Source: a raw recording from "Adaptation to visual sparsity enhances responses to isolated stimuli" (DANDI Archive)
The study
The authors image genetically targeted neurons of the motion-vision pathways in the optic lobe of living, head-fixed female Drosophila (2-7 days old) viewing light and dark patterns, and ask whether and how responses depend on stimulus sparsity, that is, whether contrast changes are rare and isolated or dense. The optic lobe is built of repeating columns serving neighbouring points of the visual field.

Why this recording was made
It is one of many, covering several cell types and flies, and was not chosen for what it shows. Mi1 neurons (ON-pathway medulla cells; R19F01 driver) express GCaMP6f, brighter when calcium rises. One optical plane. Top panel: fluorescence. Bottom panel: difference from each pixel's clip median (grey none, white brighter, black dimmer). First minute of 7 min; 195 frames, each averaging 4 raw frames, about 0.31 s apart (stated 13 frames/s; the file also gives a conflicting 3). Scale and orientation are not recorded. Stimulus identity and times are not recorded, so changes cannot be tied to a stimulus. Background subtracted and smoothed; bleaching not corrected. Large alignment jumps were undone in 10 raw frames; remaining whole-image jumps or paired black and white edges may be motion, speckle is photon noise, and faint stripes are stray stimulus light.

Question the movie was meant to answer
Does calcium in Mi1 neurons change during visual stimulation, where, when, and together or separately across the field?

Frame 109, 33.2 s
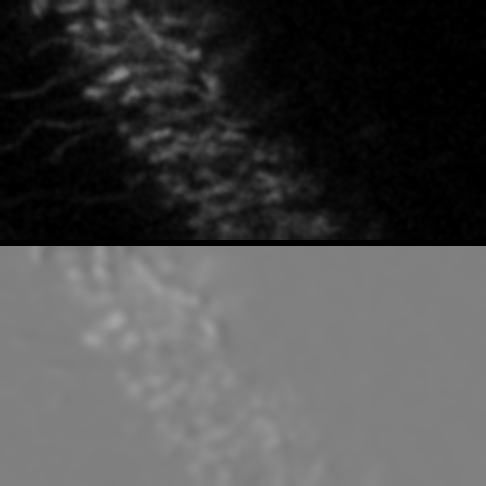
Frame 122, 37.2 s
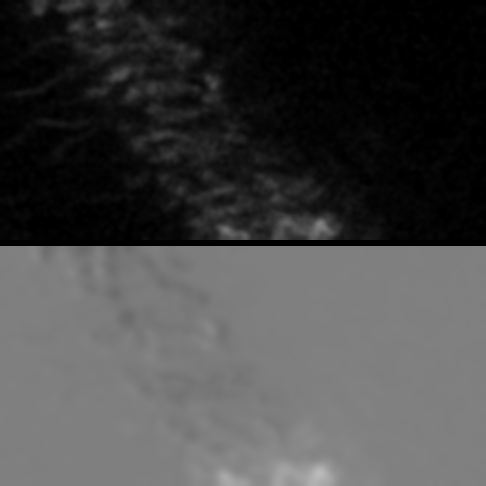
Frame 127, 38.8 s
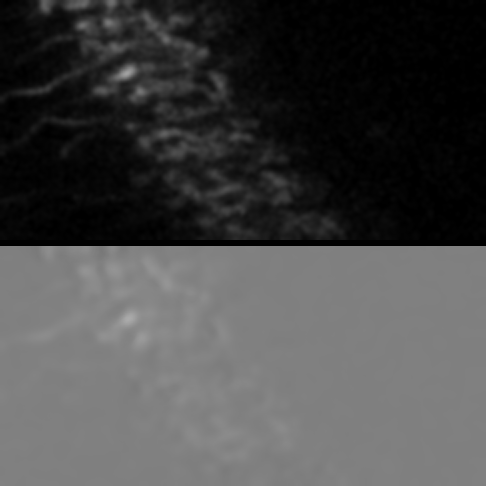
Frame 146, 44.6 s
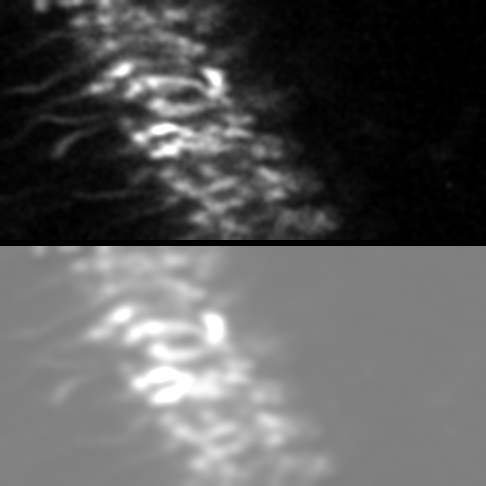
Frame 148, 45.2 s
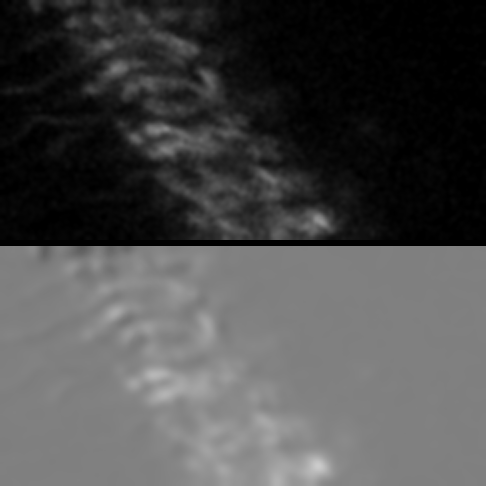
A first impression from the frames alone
One putative column fluctuates both above and below its median between sweeps, and ends equivalent sweeps in opposite states. Frames: this stripe stands out above its flanks at 27.1 s and 33.8 s, weakly at 54.5 s, and (earlier notes) at 29.5 and 33.5 s. The same stripe is a below-median patch at 40.9, 42.5, 51.4, 52.6 and 56.0 s. Just under 2 s after comparable toward-tuft fronts it holds a positive residue once (27.1 s, front at 25.2 s) and a dip once (51.4 s, front at 49.8 s), so the sweep alone does not set its after-state. Established: L1 glutamate inhibits Mi1 in the dark, so a column could be pushed either way by local contrast. Inference: this column may receive extra sparse light and dark input, have a higher tonic calcium level, or switch slowly between states. The stripe follows anatomy across the band, which a simple in-plane shift would not predict, but a tilt in focus could mimic it.

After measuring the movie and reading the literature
One column's apparent dips are mostly resting level
A strip of fly vision neurons really does light up on its own now and then, but most of its 'dark' moments look like near-resting brightness judged against a reference that its own activity had raised; one small dip remains unexplained.

The test this finding most needs, matching rises and dips to a stimulus log, cannot be run. A second test, dips against an independent rest level, came out partly against my reading: in frames 134-143 the strip is 14% below a held-out reference (interval -4.5 to +2.2%), or 9% below its lower quartile, and the neighbouring loop is 7% low.

Mi1 cells repeat once per column of the medulla, so a strip brightening alone is most simply a column answering its own point in space. The strip at displayed rows 120-158 has 10 rise onsets above every other region; the other four regions have 1, 0, 1 and 1. The rises span the band's whole width, reach 49-165% above floor in the frames measured, exceed noise of about 3%, and remain after regression on movement and focus. This half is sound in this one fly and minute.

The dips are mostly a matter of reference. The panel subtracts each pixel's clip median, and this strip's median is 46% above its floor, against 24-30% elsewhere. The five cited dips are 22-34% below the median but 0-15% below held-out rest, and 1 of 5 passes the reference's 2.5% limit. That test finds 91% of injected 20% dips but only 26% of 10% dips, so large dips are excluded and small ones are not.

The reader was right that the front alone does not set the after-state: the strip is clearly raised after 3 of 9 fronts. But 'opposite states' is too strong. After the front at frame 85 the strip rises afresh (0.50 to 0.90), and at frame 168 it is 0.4% from held-out rest.

I withdraw one argument. A correlation across four movies, used as support for the display explanation, is nearly algebraic and survives time shuffling.

Excerpting and display can produce the effect: a one-minute median that includes an active period makes rest look dark. Averaging four raw frames blurs brief events but cannot create a single-strip rise; eight-bit compression limits small dips; one plane cannot show neighbouring columns above or below.

Local rises were also seen in 2 of 3 other movies, by an insensitive test. Their cause is untested. Mi1 is known to rise at light on and return to baseline at light off, and L1 can lower its calcium, so either sign is plausible. The source paper could not be opened. What remains is an ordinary local response, a reference artefact, and one small unexplained dip.

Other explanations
1) A real small dip below rest, e.g. dark input through L1. For: -14% at 134-143, outside the reference interval, unlike low1, low2, up0. Against: loop shares half of it; -8.7% against the lower quartile, so the reference may hold slight activity; one stretch of four. Probability that some real dip exists: 0.3.
2) Slow switching of the column. For: rises cluster in 87-115. Against: rises restart separately and last about 1-4 frames; loop is also raised then (+35%, stripe +58%). Probability 0.08.
3) Focus or motion. Shifts plus a focus index measured outside the stripe explain 18% of stripe variance in 111 quiet frames; events remain (110 residual 0.97, 90 0.58, 62 0.34). A focus change could contribute to a 10% dip: the index is 0.93 at 139 against a quiet median of 0.92, which gives no sign of it. Probability 0.03 for rises.
4) Stray stimulus light: rises follow arbors and stop at the band edge. Probability 0.02.
5) Spontaneous or state-driven rises: inseparable without the log. Probability about 0.15.

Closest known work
Nearest: PMC13211874 (opened): Mi1 with GCaMP6f rises at light on and returns to baseline at light off; fast ON, slow OFF receptive field. Same cell, indicator and rises; differs in known stimuli and averages. Left as new: nothing established; only an untested small dip in one stripe.
PMC6079023 (opened): L1 activation lowers Mi1 calcium, so a true dip is possible.
PMC6823504 (opened): Mi1 voltage and glutamate at about 13 Hz; no such column claim in passages read.
PMC8967382 (opened): lamina input to the ON pathway; cites strong, fast Mi1 contrast adaptation.
PMC10168698 (abstract only): walking changes brain-wide activity; relevant to the spontaneous rival.

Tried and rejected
WITHDRAWN: the correlation across blocks between deepest value against median and median/floor (-0.55 to -0.93) is not evidence; it is nearly algebraic and survives time shuffling (-0.86). Depth against each block's own floor does not follow median/floor (rho -0.08, p 0.81). WITHDRAWN: '-3 to +14% of floor' as proof of no dip, since that floor was circular. Motion regression R2 0.30 included frames with failed alignment; without them 0.18 with focus added. Not runnable: stimulus alignment, z-stack focus correction, raw 13 Hz traces, all 7 minutes. Image rows stand in for the column axis; columns were not segmented.

